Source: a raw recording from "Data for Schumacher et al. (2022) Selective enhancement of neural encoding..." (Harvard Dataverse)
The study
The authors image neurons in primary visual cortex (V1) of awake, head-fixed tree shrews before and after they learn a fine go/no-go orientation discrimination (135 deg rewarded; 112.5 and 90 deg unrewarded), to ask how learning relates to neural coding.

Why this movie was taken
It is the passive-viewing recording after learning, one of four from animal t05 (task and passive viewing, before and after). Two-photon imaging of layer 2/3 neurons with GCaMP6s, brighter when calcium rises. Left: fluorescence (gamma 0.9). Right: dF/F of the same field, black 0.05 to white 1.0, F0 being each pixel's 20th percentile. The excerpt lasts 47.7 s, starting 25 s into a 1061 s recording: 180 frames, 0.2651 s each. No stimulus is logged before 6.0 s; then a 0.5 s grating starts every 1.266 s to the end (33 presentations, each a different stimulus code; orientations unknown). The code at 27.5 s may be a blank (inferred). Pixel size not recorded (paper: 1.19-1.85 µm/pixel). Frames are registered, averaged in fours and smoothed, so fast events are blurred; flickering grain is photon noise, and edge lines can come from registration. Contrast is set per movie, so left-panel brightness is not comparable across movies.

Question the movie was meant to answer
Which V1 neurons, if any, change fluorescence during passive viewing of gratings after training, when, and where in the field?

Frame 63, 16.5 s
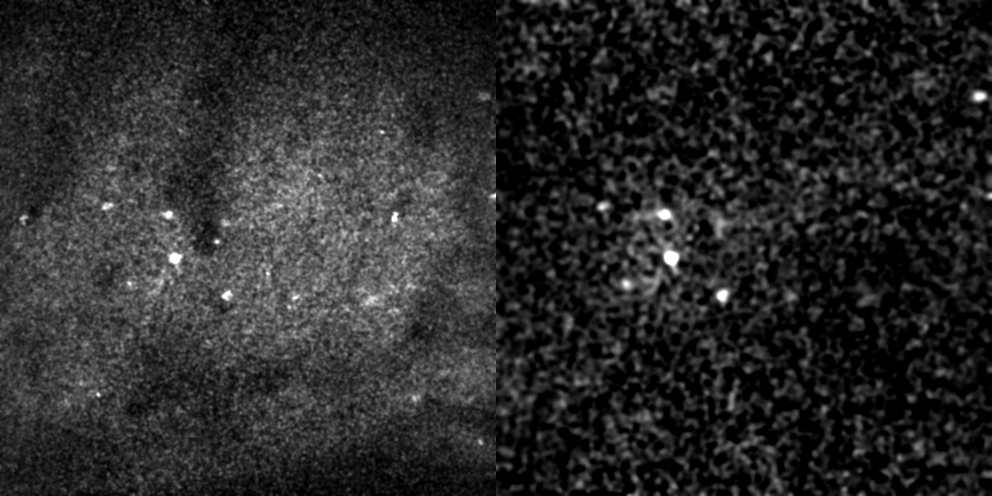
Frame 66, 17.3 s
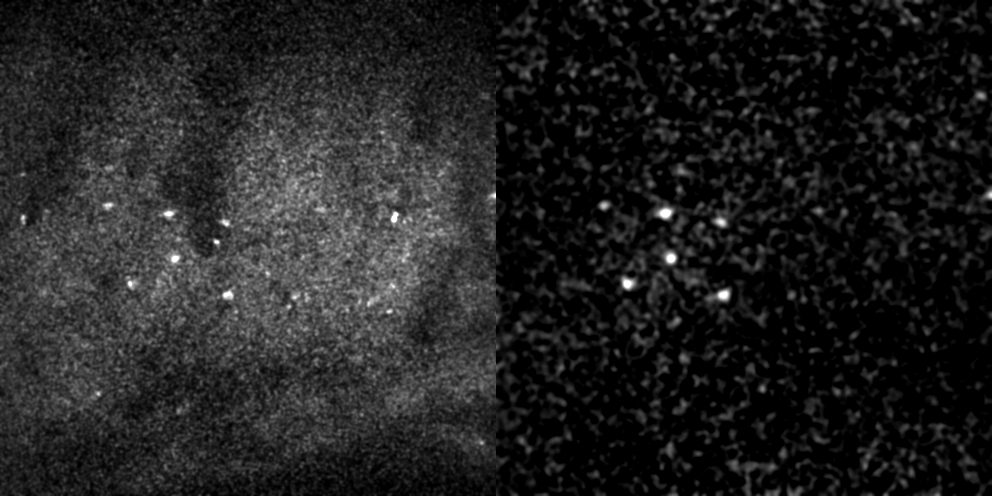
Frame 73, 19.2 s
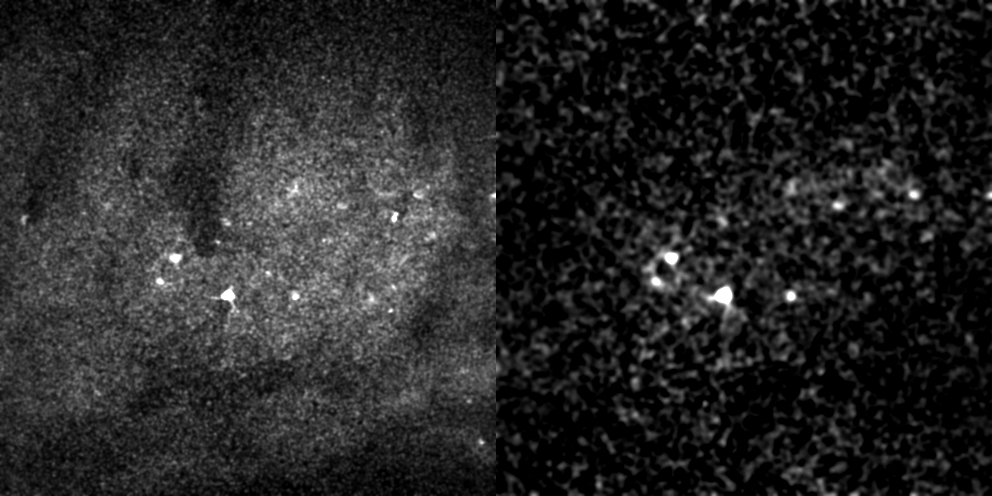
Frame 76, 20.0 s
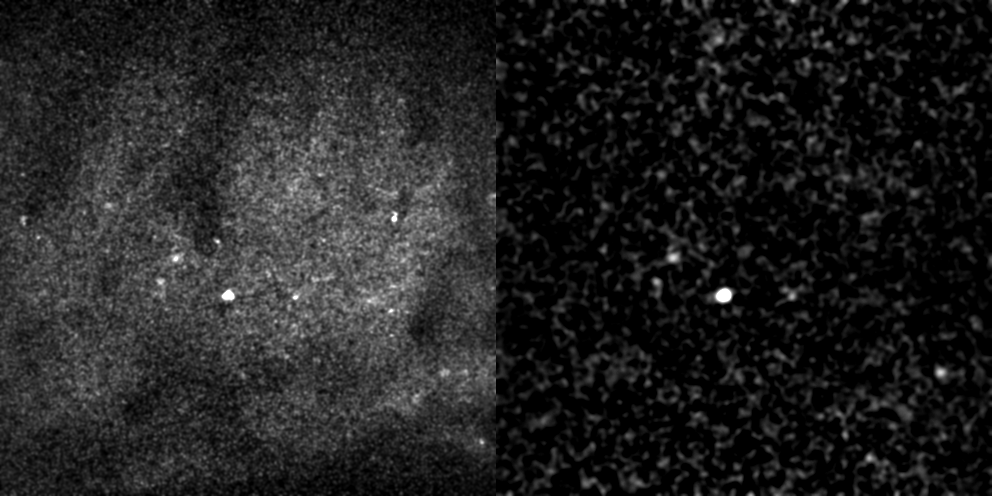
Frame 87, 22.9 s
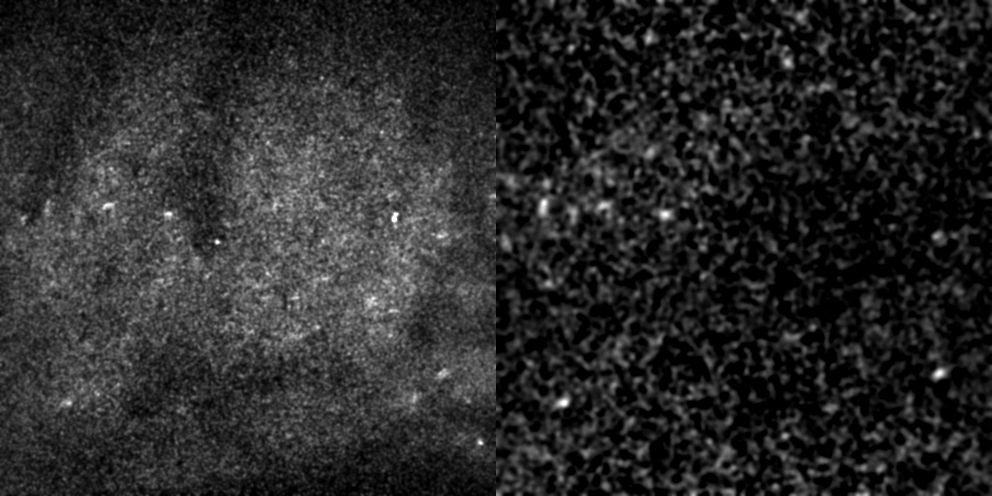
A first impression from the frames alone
The same shadow-end ensemble reassembles for different stimulus codes, but with members dropping in and out. The frames show the lead cell, upper cell and below-centre neuron together around 16.5-17.3, 25.3-25.8 and 36.8-37.0 s, although no code repeats. Membership changes: the upper cell is strong at 16.5 and 37.0 s but weak at 25.3 s. The lower-left cell is present at 17.3 and 25.8 s but missing at 37.0 s. At 43.4 s the lead, upper and lower-left cells fire without the below-centre neuron. Shared orientation preference would explain the recurrence. The changing membership could mean small differences in orientation or phase, trial-to-trial variability, or a recurrent ensemble that completes only partially (inference).

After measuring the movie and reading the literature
Overlapping tuning, not a fixed cell team
Four neighbouring visual-cortex neurons fire in changing combinations mostly because three of them follow staggered, overlapping ranges of one inferred grating property, probably orientation; the fourth is poorly predicted, and no sign of a group that only partly completes was found.

The decisive test is missing: grating orientations are unknown and no code repeats, so tuning cannot be measured directly, nor variability within one stimulus. What follows uses an inferred stimulus axis, in four cells of one animal.

The observation is real. Any of the four cells beside the vessel shadow responded at 17 of 32 presentations, at least two at 6, and all four at only 2. The 6 joint events have 5 different combinations, including two the reader missed, at 13.6 and 18.7 s; absences are near zero.

Why do they recur together? Diffuse fluorescence away from the cells forms oblique bands and places the codes on a ring with the putative blank nearest the centre. I infer that the ring is orientation. Fitted preferences are staggered: below, lead, lower-left, upper. Ring position predicts held-out responses for three of four cells in both movies, at all sixteen movie-by-setting combinations. Once it is removed, shared correlation disappears: 0.34 to -0.01 after learning and 0.21 to -0.04 before. Tuning from before learning predicts later responses in four of four cells.

Several results count against a complete account. Lower-left is not reliably predicted: its score is negative in all eight pre-learning settings and positive in only three of eight post-learning ones. Reverse transfer is weak for lead and lower-left. Within their active arcs the cells were silent 15 times against 29 responses after learning, and 8 against 31 before; most of the former come from one outlying response of the below cell, whose arc is then no tighter than chance. One linear order explains the post-learning patterns only at low thresholds, and never the pre-learning ones. A mistimed first window gave poor fits and positive residuals. A second grating property or independent failures must add to orientation; the movie cannot say which.

A partly completing ensemble is unsupported rather than excluded. Simulated whole-group failure was detected in 61-84% of runs; completion by subgroups was not simulated. Nothing here tests wiring.

Could processing create this? Clipping distorts strong amplitudes and may hide responses of the below cell during plateaus. Frame averaging and smoothing blur onset times. The excerpt shows each code once, and pre and post sample different codes. None readily makes one cell silent while its neighbour responds, and results survive a wider mask and no neuropil subtraction.

Nearest opened work is on lasting mouse ensembles with stable and flexible members and stable V1 tuning across training. The source paper could not be opened. What remains is an ordinary example of overlapping tuning.

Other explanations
1. A second grating parameter (direction, phase or spatial frequency) sets the exceptions: 60%, compatible with the main account. For: exceptions are near all-or-none; post lead silent at 13.6 s (ring 133 deg) but active at 125 and 162; lower-left silent at 36.4 s (115 deg) but active at 98 and 125; pre presentations 4 and 0 drive lead without lower-left, 1 and 6 the reverse. Against: codes unknown, so untested.
2. Independent trial-to-trial failure of single cells sets the exceptions: 30%. For: residuals uncorrelated. Against: untestable without repeats.
3. Recurrent ensemble that completes only partially: 8%. It predicts positively correlated residuals; none in 16 of 16 well-timed analyses, though the mistimed window gave about +0.18. Limited power: simulated shared failure was detected in 61, 72 and 84% of runs at failure rates 20, 30 and 50%. The simulation covers whole-group failure, not subgroup completion, so a weak or subgroup effect is not excluded.
4. Clipping, smoothing, motion or neuropil bleed makes the membership changes: 3%. Results persist without neuropil subtraction and with a 100 px mask.

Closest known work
Nearest opened: PMC8376248 (passages), mouse layer 2/3 ensembles across weeks with stable and flexible members. Same: recurring visual-cortex groups with changing membership. Differs: mouse, groups defined by coactivity across days rather than by stimulus.
PMC9233699 (passages): mouse V1 tuning stable in cells that remain responsive after training, with more drift after visual discrimination. Same: preferences kept before and after learning. Differs: species, known stimuli.
PMC5519560 (passages): mouse V1 neuropil reliable and able to decode grating direction. Same: neuropil read-out. Differs: no columnar map.
Abstract only: PMC5054398 (zebrafish tectal ensembles vary by trial and orientation); PMC9524828 (columnar orientation maps).
Left as new: only this worked example in one tree shrew; no new principle.

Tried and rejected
Window starting 0.2 s after logged onset missed rises; a lag scan favoured about -0.1 s and the window was moved; results hold for lags -0.2 to +0.1 s. Window averages without decay removal mixed successive stimuli. 'Lead cell anticipates the stimulus' dropped: several cells show the same early half-rise. 'Membership follows one linear order' demoted: threshold-dependent and fails in pre. Blank (post) and truncated last presentation (pre) excluded.

